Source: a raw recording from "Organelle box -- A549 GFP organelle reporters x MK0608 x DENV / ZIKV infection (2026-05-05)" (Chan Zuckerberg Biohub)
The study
Live A549 human lung adenocarcinoma cells carry one GFP organelle marker and one mCherry virus reporter, and are imaged with or without dengue or Zika virus, and with the viral replication inhibitor MK-0608 or its solvent DMSO.

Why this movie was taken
It is one of 16 fields of the Zika virus plus DMSO well, part of a systematic collection; it was not chosen for what it shows. Uninfected wells with DMSO or MK-0608 were filmed with the same marker. Top left: GFP-TOMM20 (mitochondrial outer membrane), maximum projection that may not span the whole cell depth. Top right: label-free phase, one plane. Bottom left: mCherry pAL17, a ZIKV translocation sensor; from general knowledge, such sensors are anchored in the endoplasmic reticulum and enter the nucleus if cut by the viral protease. Bottom right: merge, GFP green, mCherry magenta. Only 4 frames, at 0, 6, 12 and 18 h after the first; filming began a few hours after virus was added, dose not given. Cells can move, divide or detach unseen between frames. 0.353 µm per pixel. Fluorescence has gamma 0.7 and fixed contrast, and the brightest parts can saturate; no bleaching, drift or focus correction.

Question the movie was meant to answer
Do the sensor's location, the mitochondria or the cells' appearance change over 18 h in the virus-treated well, and if so how?

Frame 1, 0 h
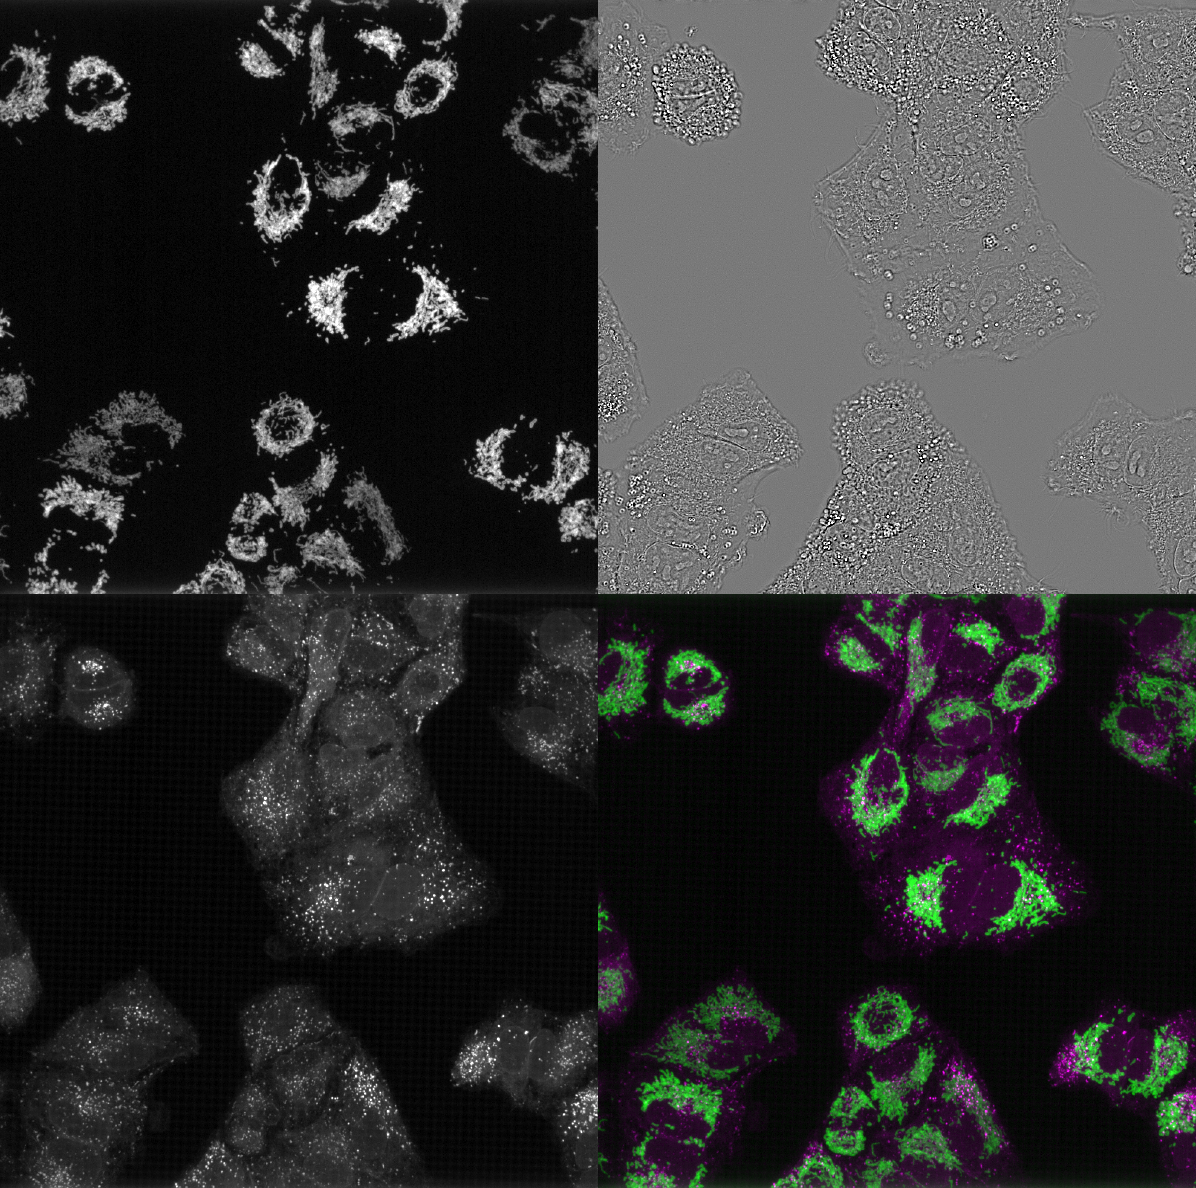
These are A549 lung epithelial cells, growing in flat islands with free space between them. TOMM20, part of the import complex in the outer mitochondrial membrane, marks the mitochondria, which make ATP and host antiviral signalling. Zika virus replicates on remodelled ER membranes, where its NS2B-NS3 protease cuts the viral polyprotein. The pAL17 sensor is probably held at the ER until that protease releases it to the nucleus, so nuclear mCherry would report viral protein production, not simply virus entry. DMSO leaves replication unblocked.

At this first time point the cells show no clear sign of advanced infection. Most are well spread and attached, and their mitochondria form dense networks of short tubules ringing or capping the nucleus. Several neighbours carry mitochondria on opposite, outward-facing sides of their paired nuclei, and a rounded pair shows a boundary between two mitochondrial arcs, so some are probably recent sister cells. The sensor gives a dim haze with bright cytoplasmic puncta; a few nuclei are faintly visible, but none stands out strongly. The puncta may be lysosomes, since mCherry resists degradation there, or sensor aggregates. The granules and vesicles in phase, dense in some cells, are already present and so cannot by themselves be read as viral damage.

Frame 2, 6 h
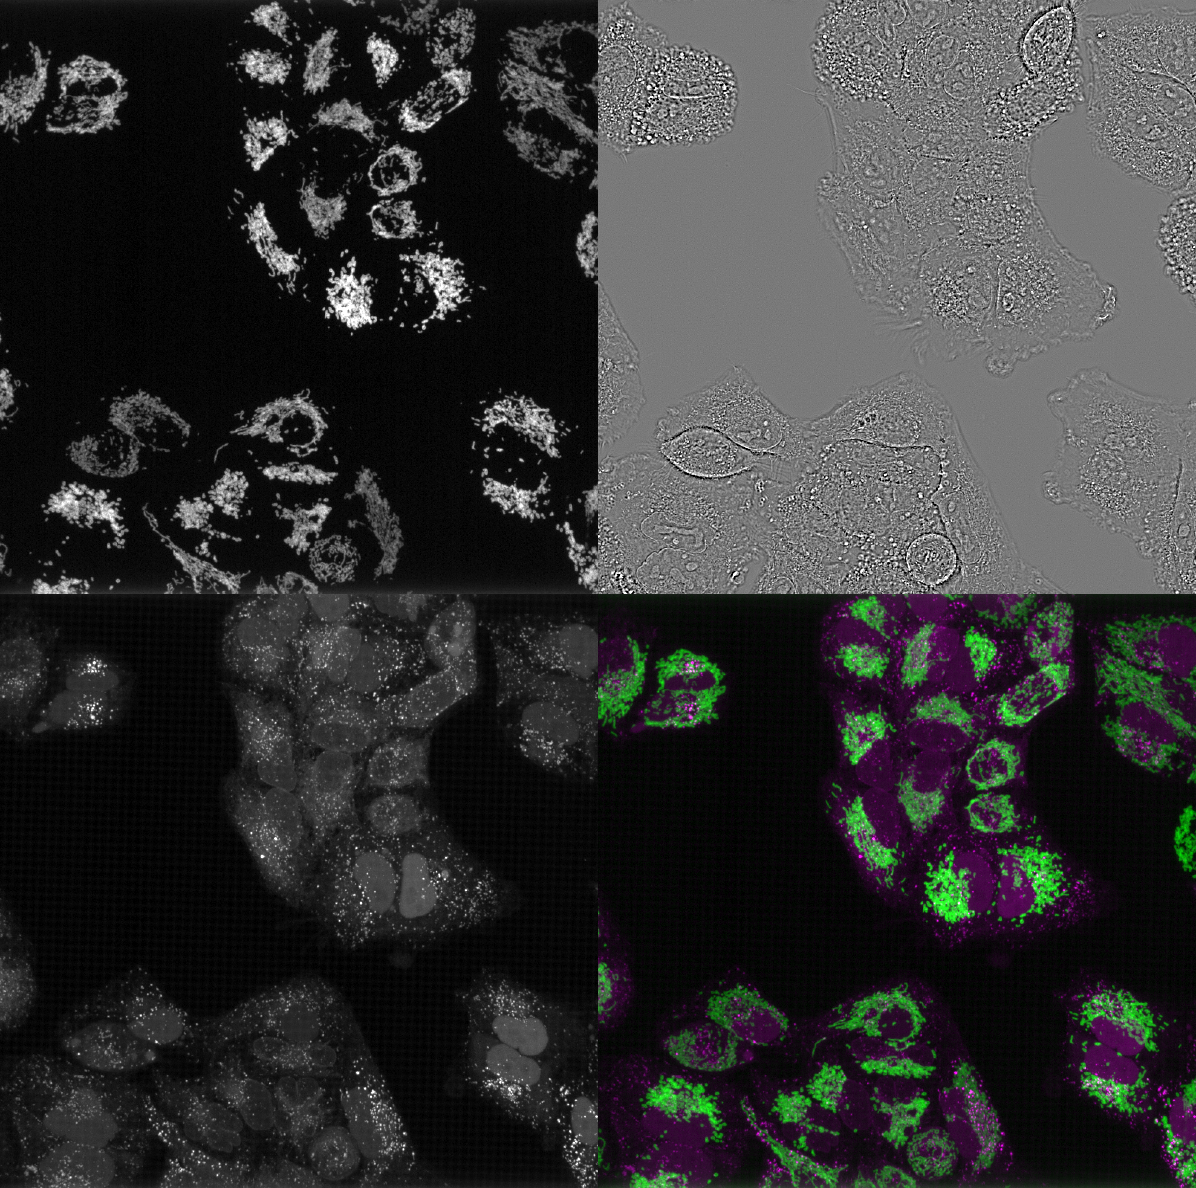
The sensor has begun to collect in nuclei, consistent with Zika protease now being made and cutting it free of its probable ER anchor. The paired cells at the lower end of the central island, and another pair in the island to the right, now have evenly filled nuclei, about twice as bright as the pairs' nuclei in the same places at 0 h. Many other nuclei are fainter, so the response is uneven, probably because infection started or progressed at different rates. In uninfected wells nuclei stay almost all unfilled over the same 6 h. The cytoplasmic puncta persist, and uninfected cells have them too, suggesting a separate, non-releasable pool.

Mitochondria do not respond alike in the two strongly positive pairs. The right-hand pair's network breaks into more and shorter pieces, some scattered away from the main mass, while the lower central pair's is not measurably shorter, and neither thickens. Some dimmer-nucleus cells also have fragments, and others with visible nuclear sensor keep tubules, so sensor release and fragmentation are not tightly coupled here.

The cells remain attached. Two small neighbours where one mitochondrial crescent lay are probably daughters, so division seems to continue. A few compact, sharp-edged cells have sensor spread through the cell with no distinct nucleus, so they are probably in mitosis, though stress rounding is possible.

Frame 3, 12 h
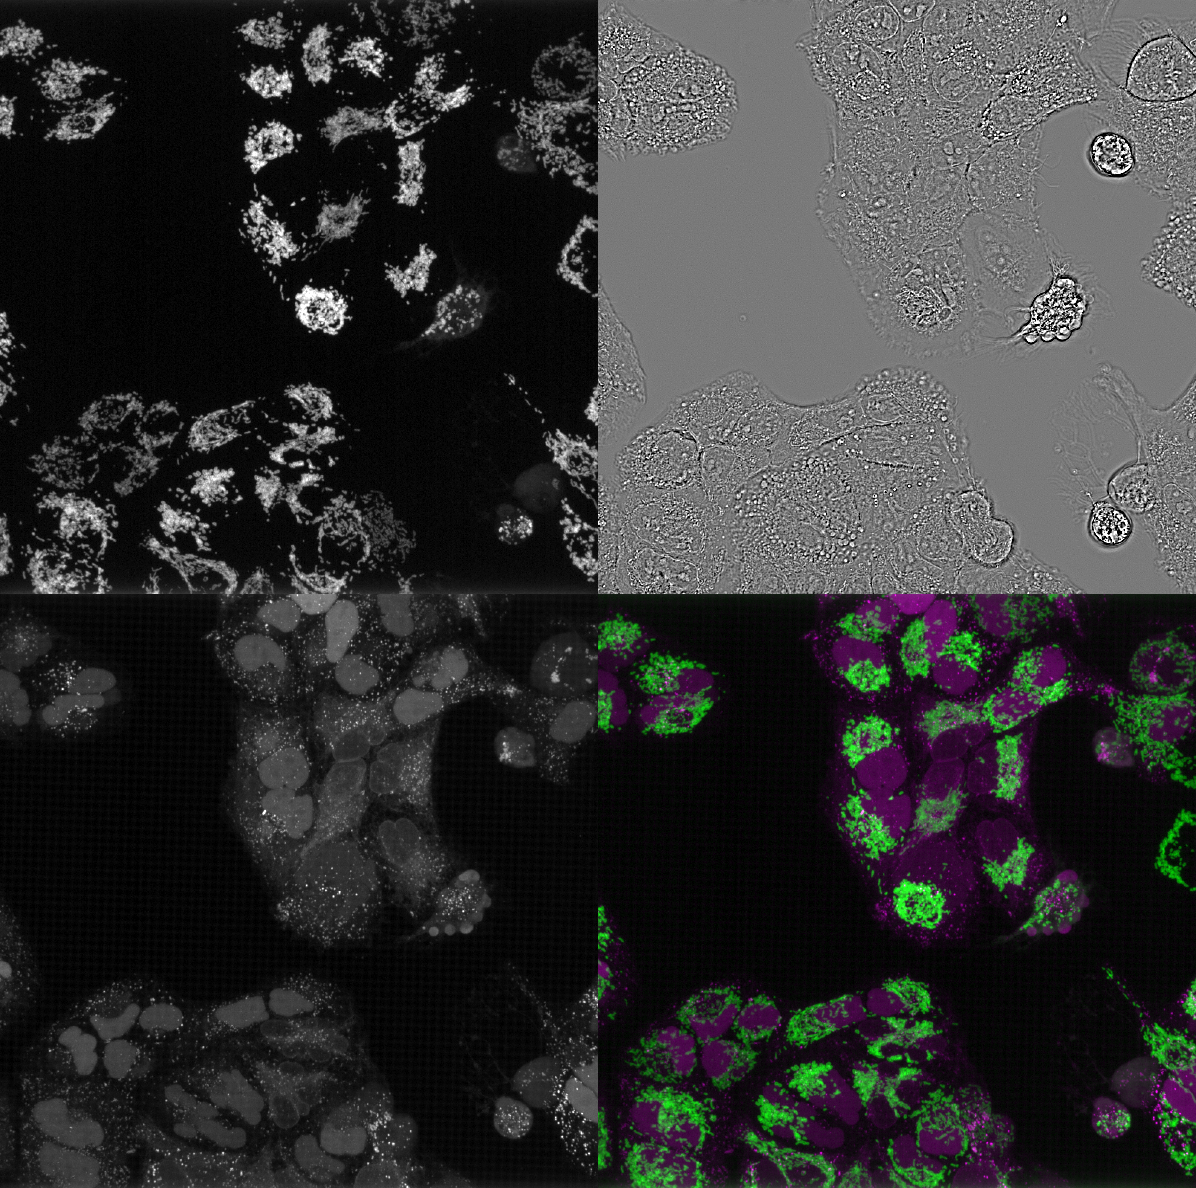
Nuclear mCherry has spread from a few cells to much of the population, most likely because Zika protease is now active in cells that lagged at 6 h: roughly twenty nuclei stand out, against two or three before. Nuclei at the top of the central island and in much of the lower-left island are evenly filled. Several mid-island nuclei remain no brighter than their cytoplasm and keep a bright rim, like nuclei in uninfected wells, as expected for uncut sensor in the ER-continuous nuclear envelope. Some filled nuclei are already notched or crescent-shaped around a zone of cytoplasm with faint sensor haze, perhaps ER gathered into a viral factory.

Cells have also begun to die. Where the strongly positive right-hand pair lay spread, two rounded cells sit beside faint retraction remnants; a shrunken, blebbing cell lies where the lower central pair was, and another rounded cell with hazy TOMM20 sits beside the upper-right island. TOMM20 is dim and diffuse, with clumped dots in most of them, so the mitochondrial networks have collapsed. Those at the two pairs' positions are probably the same cells, with cleavage preceding apoptosis-like death, though the intermediate steps went unseen. Beside the blebbing cell, a still-spread cell, probably its partner, has sensor spread almost evenly through nucleus and cytoplasm.

Many newly positive cells stay attached and keep short tubules, so sensor release does not require mitochondrial collapse. A rounded cell in the upper-right island, with mitochondria around a cleared centre and no distinct sensor-filled nucleus, is probably in mitosis. Larger vesicles in the lower-left island are weak evidence of infection, since some uninfected cells are packed with them.

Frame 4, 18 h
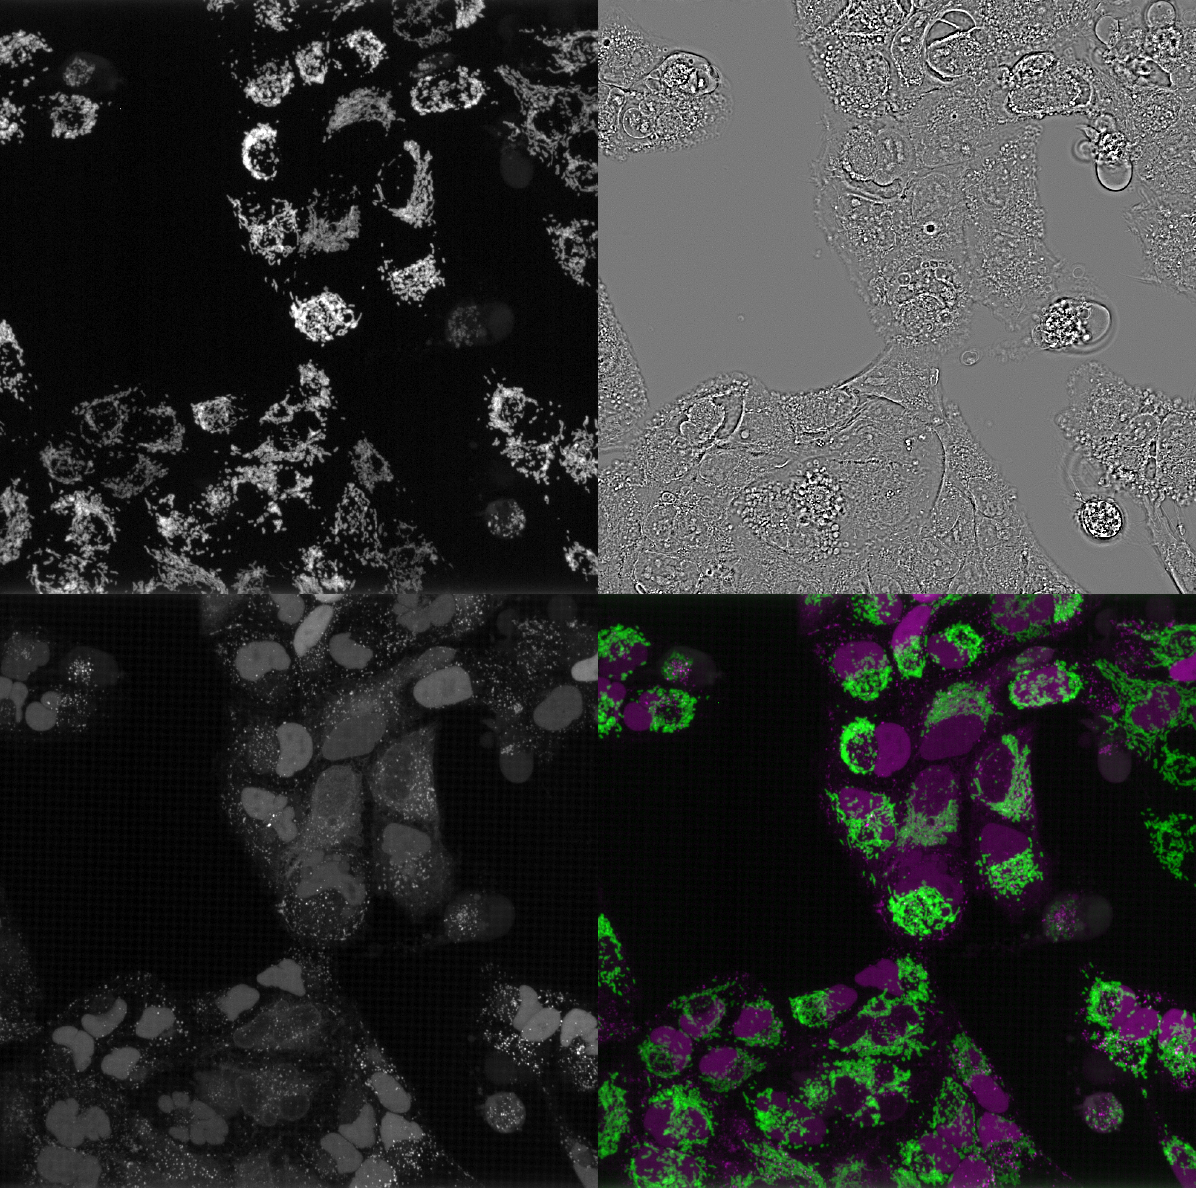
Sensor release advances only a little further: about two dozen nuclei now stand out, compared with roughly twenty at 12 h. One mid-island nucleus that was only rimmed has filled evenly but modestly, and so has one lower in the island; their neighbours, including the one to the right and some in the lower-left island, are still no brighter than their cytoplasm, so infection still looks asynchronous. The spread cell at the island's lower end, whose sensor was diffuse at 12 h, again has a distinct sensor-filled nucleus, now lobed and curved over its mitochondria. Its envelope may have opened and reformed, perhaps in a failed division, if this is one cell throughout.

Notched or crescent-shaped nuclei are now more numerous, most clearly at the central island's left edge, where the nucleus curves around a round zone encircled by mitochondria. In infected A549 cells, Zika gathers replication sites and modified ER beside the nucleus inside a vimentin cage (PMC13288479), and Zika compartments are usually ring-shaped around the centrosome (PMC13517270), so this is probably such a factory, though no marker here identifies its contents. In the heavily vesiculated lower-left cell, vesicles cluster beside a nucleus already lobed at 12 h.

The dying cells at the central island's lower edge and by the upper-right island now carry large, smooth balloons with dim, diffuse TOMM20, suggesting late membrane failure. Of the two rounded right-hand cells, one stays compact and the other has almost vanished. In the upper-left island, a cell with a filled nucleus at 12 h has rounded up, and its sensor now spreads dimly through a swollen body, as if the nucleus had leaked. Most positive cells remain attached with short mitochondrial tubules, so death trails sensor release. Uninfected fields over the same hours show few filled nuclei, which links sensor release to the virus-treated well.

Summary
These A549 cells probably hold the pAL17 sensor at the ER until Zika NS2B-NS3 protease cuts it free to enter the nucleus, so nuclear mCherry would report viral protein production. At 0 h, nuclei were dim, mitochondria formed dense tubular networks around them, and cells were spread and attached. By 6 h, nuclei had filled strongly in two pairs of neighbours and weakly elsewhere; mitochondria had clearly broken up in only one pair. The main step came by 12 h, when roughly twenty nuclei stood out and some were already notched. Shrunken or rounded cells with hazy, clumped TOMM20 lay where the earliest positive pairs had been, probably members of those pairs dying after viral protein production. By 18 h release had spread only slightly further, to about two dozen nuclei, and several laggards remained unfilled. Notched nuclei were more numerous, and some dying cells had swollen into smooth balloons. Most positive cells remained attached and kept TOMM20-positive tubules or fragments. Sensor release can thus precede mitochondrial collapse by hours, and its uneven timing probably reflects asynchronous infection.

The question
Yes for the sensor, and for some cells' appearance. Distinctly filled nuclei rise from none at 0 h to two or three at 6 h, about twenty at 12 h and two dozen at 18 h. Two other fields of this well follow the same course, whereas two uninfected DMSO fields never show more than about three; an uninfected MK-0608 field shows none at first and a few by 18 h. Appearance changes through rounding and blebbing at 12 h, ballooning at 18 h, and nuclei dented at both times; the two uninfected DMSO fields show little such death and gain more cell-covered area. Mitochondria collapse in dying cells. In living cells the change is small: the mean TOMM20-positive piece shortens from about 6 to 5 µm in this field and in a second field of the well, but less in a third, where it overlaps the slight changes in uninfected fields. Zika is therefore the likely cause of sensor release. With one infected well, and fields that may overlap, a well effect cannot be excluded; an infected MK-0608 well would test dependence on replication. Six-hour gaps hide the order of events within cells.

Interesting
1. Paired neighbours fill together at 6 h, and two rounded cells replace the right-hand pair at 12 h. Sisters may inherit infection from one mother, or virus may pass between neighbours. Confidence is moderate for the pairing and low for the cause. Lineage tracking at short intervals would separate these.

2. Nuclei curve around cytoplasmic zones at 12 and 18 h, one clearly ringed by mitochondria at 18 h. In infected A549 cells, Zika replication sites cluster beside the nucleus within a vimentin cage (PMC13288479), so these may be viral factories, though a swollen centrosomal region or vacuole is possible. I am fairly sure of the shape, less of its content. Staining for double-stranded RNA, NS3, ER and vimentin would tell, with infected MK-0608 cells as a comparison.

3. The lower central pair was bright at 6 h. At 12 h a dying cell lies there beside a spread cell with diffuse sensor, and at 18 h that cell has a filled, lobed nucleus again. If it is the surviving partner, its sensor left the nucleus and returned, perhaps because the envelope opened in a failed division; temporary leakage or cell fusion is also possible. Identity is uncertain, so confidence is low. Frequent imaging with DNA and nuclear-envelope markers would test it.

